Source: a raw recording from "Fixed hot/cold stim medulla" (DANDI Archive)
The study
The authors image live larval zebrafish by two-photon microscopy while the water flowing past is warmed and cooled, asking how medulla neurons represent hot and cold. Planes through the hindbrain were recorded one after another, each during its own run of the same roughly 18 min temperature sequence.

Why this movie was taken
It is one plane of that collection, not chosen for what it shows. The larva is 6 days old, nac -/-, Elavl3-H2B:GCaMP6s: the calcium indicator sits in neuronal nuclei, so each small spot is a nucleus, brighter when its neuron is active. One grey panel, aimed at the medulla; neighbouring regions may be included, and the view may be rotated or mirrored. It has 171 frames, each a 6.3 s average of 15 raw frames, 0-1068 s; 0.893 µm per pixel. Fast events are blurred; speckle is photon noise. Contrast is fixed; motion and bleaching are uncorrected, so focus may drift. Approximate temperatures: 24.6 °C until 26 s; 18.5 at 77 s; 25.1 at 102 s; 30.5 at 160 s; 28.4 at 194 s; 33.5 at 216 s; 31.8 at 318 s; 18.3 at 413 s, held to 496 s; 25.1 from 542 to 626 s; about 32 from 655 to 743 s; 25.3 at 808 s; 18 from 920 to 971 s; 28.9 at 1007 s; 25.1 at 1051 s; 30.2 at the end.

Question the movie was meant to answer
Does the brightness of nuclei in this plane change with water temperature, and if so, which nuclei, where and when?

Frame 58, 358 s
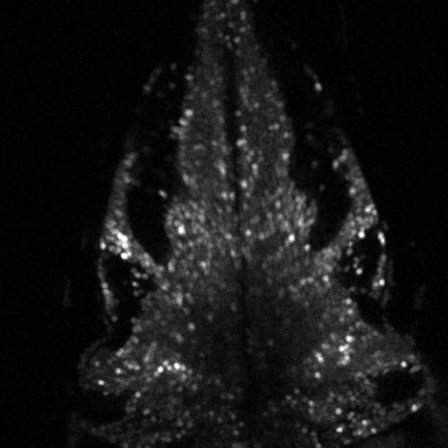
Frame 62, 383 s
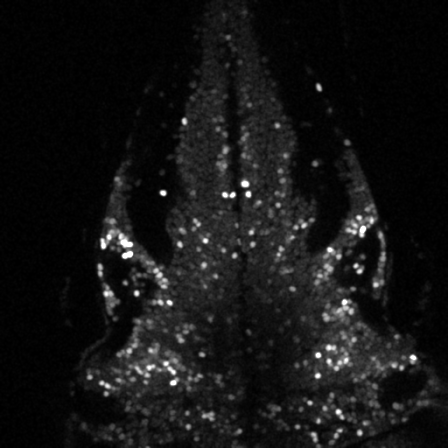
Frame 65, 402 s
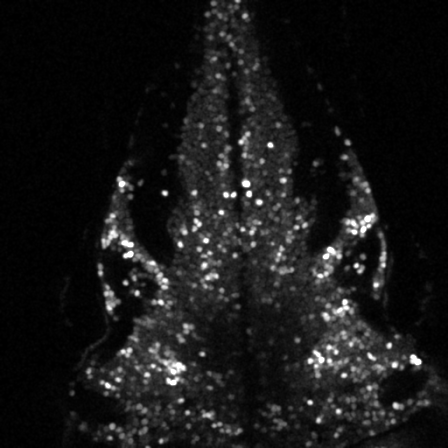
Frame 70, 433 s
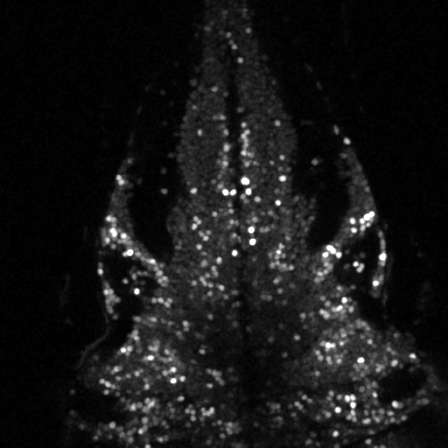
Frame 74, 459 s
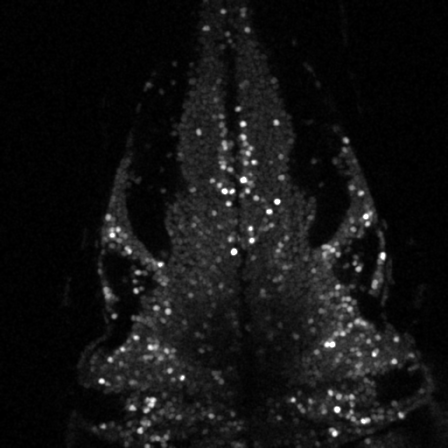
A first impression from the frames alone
Thermal hysteresis: the network is on while warm and cooling, off while cold and rewarming. Seen: these neurons brighten by about 339-358 s at 29-26 °C on the way down, yet are mostly silent by 515 s near 21 °C on the way up. The same asymmetry holds for 44 versus 88 s. They quieten when cooling pauses (823-854 s), recover when it resumes (880-898 s) and fade at constant 18 °C. Inference: they encode falling temperature or contrast with recent temperature. Slow indicator kinetics would prolong signals after cooling, not silence them, so kinetics alone cannot produce this.

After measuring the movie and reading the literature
Cold-responsive brain cells adapt to recent temperature
In one plane of a young zebrafish's hindbrain, 235 of 259 cold-responsive spots (mostly single nerve-cell nuclei) were brighter while the water cooled than at the same temperatures while it warmed, and most faded within about a minute when it simply stayed cold.

Two limits come first. Movement along the depth axis could not be measured independently, and image texture differs between cooling and warming (correlation 0.64). And one of the first reader's examples fails: at 44 versus 88 s only 41% of cells are brighter during cooling.

The main observation holds. I registered the movie, chose 259 cold-responsive spots from the first short cooling only, and tested later ramps. At 21-24 C, 235 of 259 were brighter on the way down than on the way up; 14 were clearly the reverse. The named lateral, just-rostral and rostrolateral groups all show it. The loop appears in 5 of 5 other movies, over three fish.

It arises largely because activity fades while the water stays cold. In the hold near 18 C, 167 of 226 responding cells lost over half their signal; 44 barely faded, so the network is not simply off in the cold. The mean decays over about 50 s, against 10 s on rewarming. Fading continues late in the hold with the image at a fixed position, and bright-spot counts in unregistered frames fall in three planes of this fish. Thermometer lag cannot produce fading at constant temperature; slow indicator kinetics would bend the loop the other way. In fish 71, whose water kept cooling slowly, there is little fading, which fits but does not prove the account.

The first reader offered two codes: falling temperature, or contrast with recent temperature. Pure falling temperature best predicts held-out data in only 3 of 207 cells. An adapting cold level is best in 110, a level-gated derivative in 57 and level alone in 37. So history-dependent, level-gated coding is favoured, the exact form is open, and the population is mixed. A late cooling from 29 to 25 C, soon after a cold hold, moved only 24 of 259 cells, whereas ramps from 32 C through the same temperatures moved 183 and 132; the other two planes of fish 88 agree. This rests on a few frames and a single stimulus order.

Seen: the loop, the fade and the recovery. Untested: whether adaptation lies in skin afferents, hindbrain circuits or habituating arousal. The nearest paper opened, on fly larval cold neurons (PMC9358291), already reports rate, level and direction signals, with faster inactivation. What remains is a vertebrate hindbrain case of a known kind; the dataset's own paper was not found.

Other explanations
(a) Pure falling-temperature code: best for 3 of 207 cells in plane 6 and 6 of 565 over all movies; fails the late ramp. About 0.03. A level-gated, leaky derivative wins 154 of 565 and is not excluded (~0.25; overlaps the best explanation). (b) Pure level with slow indicator: wrong loop direction; yet best for 98 of 565 cells, so a minority may be level-coding. About 0.03 for the population. (c) Thermometer lagging the fish: could add to the loop; allowing it improved the level model's fit but cannot produce fading at steady 18 C. About 0.04. (d) Axial drift: in-plane motion follows temperature, and texture differs between cooling and warming (0.64). Against: identity-free bright-spot counts fall in the hold in 3 of 3 planes of fish 88 (289 to 124, 217 to 118, 197 to 83); fading continues at fixed in-plane position, though hold-mid to hold-end texture is 0.88, not 1. It may distort single cells; ~0.05 as the cause. (e) Bleaching or clipping: second peak equals the first in plane 6 (5.79 vs 5.82); clipping is at most about 0.5% of pixels. About 0.01. (f) Habituating arousal or slow cold depression of excitability: not excluded; ~0.15.

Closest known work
Nearest opened: PMC9358291 (passages), Drosophila larval class III cold neurons: rate by a peak, cold by steady firing, direction by augmentation or suppression. Same: cold level, adaptation, directional asymmetry. Differs: insect primary afferents, noxious cold, inactivation about 3-20 s, and no distinct peak at -0.1 C/s; here central vertebrate neurons with a 40-60 s fade at about that slow rate. PMC7443704 (passages): slow- and fast-adapting cool projection neurons in the adult fly. PMC13171105 (passages): mouse cold-selective lamina I cells, with a remark that Trpm8 afferents likely adapt. PMC10957214 (passages): mouse brain states under changing versus steady temperature, not cells. Left as new: the measurement in zebrafish hindbrain and the loss of response to a late 29-25 C cooling; mouse spinal and zebrafish heat work could not be opened.

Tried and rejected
First registration timed out; rewritten. Pure level, pure derivative, lag, bleaching, clipping and silent-spot brightness were tested and do not explain the loop. Evidence against my reading kept: 14 of 259 reversed cells; 44 of 226 non-fading cells; raw 44 vs 88 s reversal in most cells (the 6-12 s indicator correction restores the loop but assumes its constant); little fade in fish 71; level or level x derivative best for 94 of 207 plane-6 cells; fish 94 near 26 C shows little cold response at all; texture control inconclusive. Averaging: 6.3 s bins and smoothing blur fast events and can shift matched temperatures by under 1 C, far short of the several-degree loop, and cannot make a fade lasting 80 s. Single planes, without projection, leave axial drift open. The cut of the last 11 raw frames is irrelevant.

